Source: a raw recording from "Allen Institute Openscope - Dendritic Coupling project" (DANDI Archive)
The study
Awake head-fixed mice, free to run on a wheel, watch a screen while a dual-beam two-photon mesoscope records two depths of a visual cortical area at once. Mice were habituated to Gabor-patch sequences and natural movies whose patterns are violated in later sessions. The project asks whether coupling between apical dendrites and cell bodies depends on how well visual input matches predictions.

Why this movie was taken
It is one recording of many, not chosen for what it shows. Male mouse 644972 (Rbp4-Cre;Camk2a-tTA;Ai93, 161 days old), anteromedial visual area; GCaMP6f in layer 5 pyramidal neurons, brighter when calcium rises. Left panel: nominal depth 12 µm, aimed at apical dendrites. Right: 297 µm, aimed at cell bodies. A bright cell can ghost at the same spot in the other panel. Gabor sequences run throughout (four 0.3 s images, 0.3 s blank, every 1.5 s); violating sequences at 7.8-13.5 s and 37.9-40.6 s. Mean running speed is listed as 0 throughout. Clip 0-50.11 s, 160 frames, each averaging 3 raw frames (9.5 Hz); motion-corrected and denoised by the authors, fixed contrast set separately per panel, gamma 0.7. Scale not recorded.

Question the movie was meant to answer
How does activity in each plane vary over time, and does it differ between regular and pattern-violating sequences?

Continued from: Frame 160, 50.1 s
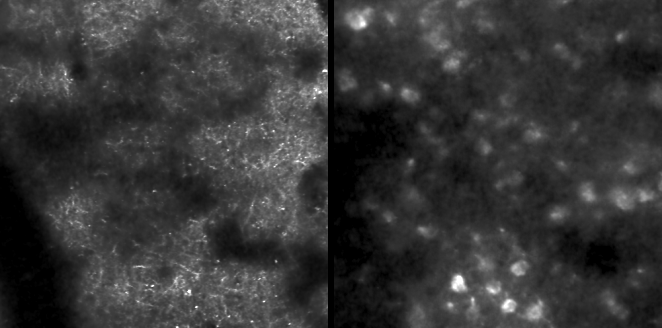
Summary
Layer 5 pyramidal neurons receive input near their cell bodies and, in other work, long-range feedback on their layer 1 tufts. Spikes and dendritic events can link the two ends. Here GCaMP6f shows calcium in both planes of a still mouse.

Layer 5 mostly worked sparsely. One or a few somata fired brief bursts, probably spike-driven, while most ring-shaped neighbours stayed steady. On this background came waves of shared activity: a modest one at 4.4-5.0 s, the largest at 24.3-25.2 s, and another at 27.4-28.7 s. Single cells fired through the first violating block (peaks at 10.7 and 11.3 s). Two upper-field neurons fired from 37.5 s, before the second block, one of them again at 39.4-39.7 s; a cluster cell burst at 49.8-50.1 s. Signals usually fell within about a second as calcium cleared.

The tuft mesh mostly held steady, with local branches and puncta flickering. Several long branches rose together at 21.7 s, peaked near 22.1 s and cleared by 23.0 s. At 24.3 s most of the mesh rose by several percent with the deep wave; weaker rises came at 28.4 and 37.5-38.1 s.

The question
Partly. The movie shows how each plane varies: somata give sparse bursts plus occasional group waves, and tufts give local events, one extended branch event and a few weak broad rises. It shows no response tied to violations. Somatic bursts occurred during violations (10.7, 11.3, 39.7 s) and regular sequences (3.8, 24.9, 28.4, 50.1 s). If anything, violating sequences were quieter: about 4 of 59 somatic rises fell in them where 11 would be expected by time, a difference that shifting the time labels produced in about 8% of cases. The two bursts around 37.8 s began before the violation. One upper-field neuron made three of its four strongest bursts at 10.7, 37.8 and 39.7 s, but the second started in a regular sequence. No violating onset recruited a tuft event. With six violating sequences and clipped peaks, a modest effect could be missed. Soma-tuft coupling is suggested in one pair, not proven, because no trunks were traced.

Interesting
1. Several tuft branches rose in the same sample at 21.7 s and cleared together while the mesh stayed steady, without a clearly matching soma. This could be a dendritic spike in one tuft, as sibling branches usually rise together in primary visual cortex (PMC6974354), or shared input to several cells. I am fairly sure of the calcium event, unsure of its origin. Sparse labelling with traced trunks, or local NMDA-receptor or calcium-channel block, could test it.

2. One mid-field tuft punctum rose with the soma by the right-hand dark gap in all three of its bursts (3.8, 24.6 and 28.0 s) and faded alongside it, far from the soma's ghost position. It may be a branch of that neuron, or both may share an input. Confidence is high for the match, moderate for a common cell. Tracing the trunk, or driving the soma alone, would decide.

3. Layer 5 cells joined group waves at 24.3 and 28 s in regular sequences, and an upper-field neuron fired at 35.9, 37.8 and 39.7 s. Brief network states or arousal could recruit cells for seconds, independently of the stimulus. Confidence is high for the grouping, low for mechanism. Pupil tracking, grey-screen controls and cell-attached recording could distinguish arousal, visual drive and residual calcium.

